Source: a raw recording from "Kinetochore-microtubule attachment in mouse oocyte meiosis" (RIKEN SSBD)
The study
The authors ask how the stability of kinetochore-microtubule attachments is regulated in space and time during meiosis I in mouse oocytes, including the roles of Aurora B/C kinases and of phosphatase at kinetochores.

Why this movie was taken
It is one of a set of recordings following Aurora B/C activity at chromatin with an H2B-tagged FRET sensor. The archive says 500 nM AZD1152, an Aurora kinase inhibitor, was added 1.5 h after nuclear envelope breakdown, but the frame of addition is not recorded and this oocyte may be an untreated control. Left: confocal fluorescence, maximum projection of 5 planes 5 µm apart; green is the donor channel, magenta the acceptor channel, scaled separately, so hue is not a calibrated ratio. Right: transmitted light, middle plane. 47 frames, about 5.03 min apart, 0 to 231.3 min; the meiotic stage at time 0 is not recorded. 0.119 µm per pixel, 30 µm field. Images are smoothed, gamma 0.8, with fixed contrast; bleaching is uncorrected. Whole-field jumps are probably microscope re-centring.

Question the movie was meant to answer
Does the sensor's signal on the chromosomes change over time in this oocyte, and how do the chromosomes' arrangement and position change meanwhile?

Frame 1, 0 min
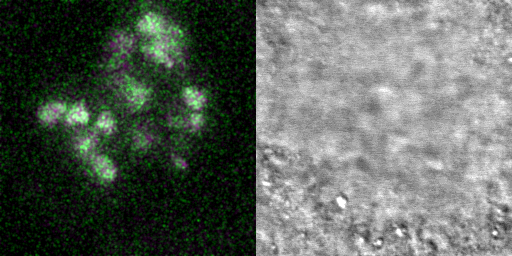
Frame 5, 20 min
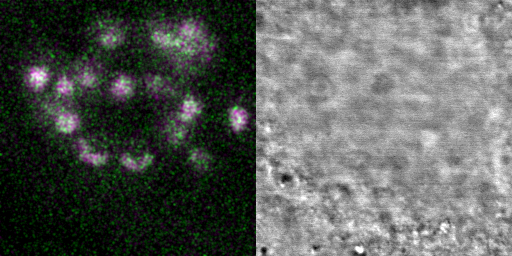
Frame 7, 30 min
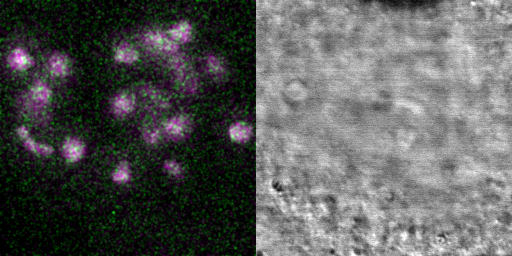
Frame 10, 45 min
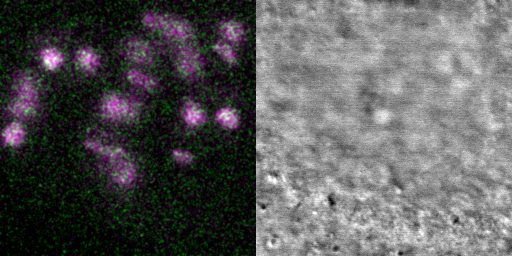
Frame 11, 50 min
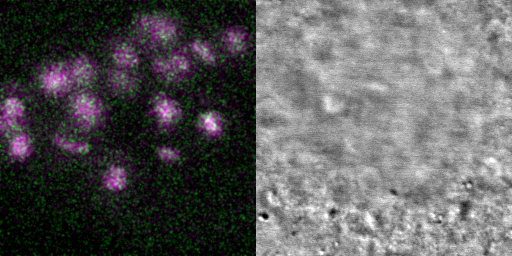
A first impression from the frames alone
Sensor acceptor-donor balance shifts once, early and chromatin-wide, then stays flat through hours of rearrangement. Frames and earlier notes: acceptor gains on donor in every group between about 10 and 45 min, with acceptor rising while donor falls; no further clear shift follows until late. Established for the published chromatin Aurora B sensor: phosphorylation lowers FRET. Inference: a fast net dephosphorylation across chromatin, either inhibitor action or a natural fall in kinase-phosphatase balance. Its time scale is much shorter than that of any alignment, so the chromatin average is uncoupled from arrangement.

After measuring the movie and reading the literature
Sensor switches once, chromosome-wide, in one oocyte
In one of four mouse egg cells filmed with a fluorescent sensor of Aurora kinase activity, the sensor on the chromosomes switched once within about 45 minutes and then stayed nearly flat for over two hours; the likeliest but untested reason is that the kinase-blocking drug had just been added.

What is untested comes first. Nothing in these files records which oocytes were treated or when, and no control with a non-phosphorylatable sensor is identified. The shift occurs in 1 of 4 oocytes. All claims below concern that oocyte, L13.

The observation holds. The chromatin acceptor/donor ratio doubles, from 0.74 to 1.48 in display units, in about 45 min. Acceptor rises 39% while donor falls 33%, which donor bleaching or a laser change cannot give, and noise slopes argue against a gain step. A maximum projection could bias dim pixels, but dim and bright chromatin give the same ratio in each frame; clipping is at most 1.5% of chromatin pixels and would understate the early donor. Projection may still blur order within or between overlapping chromosomes.

After about 10-15 min the ratio rises, with a midpoint near 23 min. By frame 6, 18 of 18 objects exceed the highest of frame 1. The shift is chromatin-wide but not strictly simultaneous: at frames 4-5 objects differ beyond noise, and by frame 6 they do not. Objects were not tracked, so no order is claimed. The ratio is then flat to about 180 min and slips by 7%.

That the chromatin average is uncoupled from arrangement is only partly supported. The plateau spans hours of movement, but the shift coincides with dispersal of the first clusters. L21 disperses with a change of only about 6%. Late in L13 the chromosomes form a streak leaving the field, so division cannot be judged.

The siblings speak against a general claim: they change by 3-8% in the same frames, and L23 divides without a ratio change. A calibration placing them nearer L13's late state is indirect, and matches neither state exactly.

Inhibitor entry is the best explanation, at about 65%. The record states AZD1152 was used at 1.5 h after envelope breakdown, and the nearest paper I opened, PMC4798973, shows an H2B-targeted Aurora sensor dephosphorylated by an inhibitor in HeLa cells. Neither the kinase nor the drug was tested here. A spontaneous fall, a medium effect and acceptor maturation remain open at lower odds.

The source paper could not be read, so whether Figure S6C plots this is inferred. The kind of response is already known; what remains is its time course in one mouse oocyte. I score it low.

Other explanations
Natural fall in kinase-phosphatase balance in prometaphase I, about 12%. For: no drug mark; coincides with dispersal of clusters; spread at frames 4-5. Against: absent in 3 of 3 siblings, though their conditions and stages are unknown; the abstract has Aurora B/C active and attachments stabilised late by progressive PP2A-B56. Untested.
Acceptor maturation, about 7%. For: both channels move the right way. Against: delayed onset, completion within 45 min, plateau, absent in siblings. Untested without a mutant sensor.
Bleaching or gain/laser change, about 5%. Against: donor bleaching cannot raise acceptor; a single-laser change moves both channels together; noise slopes are constant.
Projection, background, clipping or display artefact, about 3%. A maximum projection biases dim pixels, but dim, middle and bright thirds give the same ratio within each frame: 0.70, 0.71, 0.70 in frame 1 and 1.51, 1.53, 1.51 in frame 11.
pH or other medium effect of an addition, about 8%. No channel here tests it.

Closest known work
NEAREST: PMC4798973 (opened): H2B-targeted Aurora B FRET sensor in mitotic HeLa cells; raising ZM447439 from low to high causes kinase inhibition and sensor dephosphorylation, followed live, with bimodal high and low states. Same: sensor target, direction, chromatin average. Differs: human mitosis, other inhibitor, known addition time. Left as new: only the time course in one mouse oocyte, which the source figure probably already shows.
PMC7363986 (opened): cites Yoshida et al. 2015 for Aurora B/C inhibition in oocytes; no sensor kinetics.
PMC3461030 (opened): Rango FRET with an Aurora B inhibitor; not an Aurora sensor trace.
PMC2724008 (tried for Fuller et al. 2008; not available).
PMC5038762 (not opened; FRET review).

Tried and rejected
Transmitted-light brightness as a clock of drug addition: steps in all movies but no single shared event. Single-peak ratios: too noisy, and their ranges overlap. Noise calibration between oocytes: a hint only. L23 anaphase as a positive control: no rise, so it does not validate the sensor. L18 frame 26: no chromosomes in view, excluded. Exact synchrony: rejected at frames 4-5. Absence of division in L13: withdrawn. My earlier claim of fully non-overlapping object ranges and of <=0.2% saturation (a whole-panel figure): both corrected.

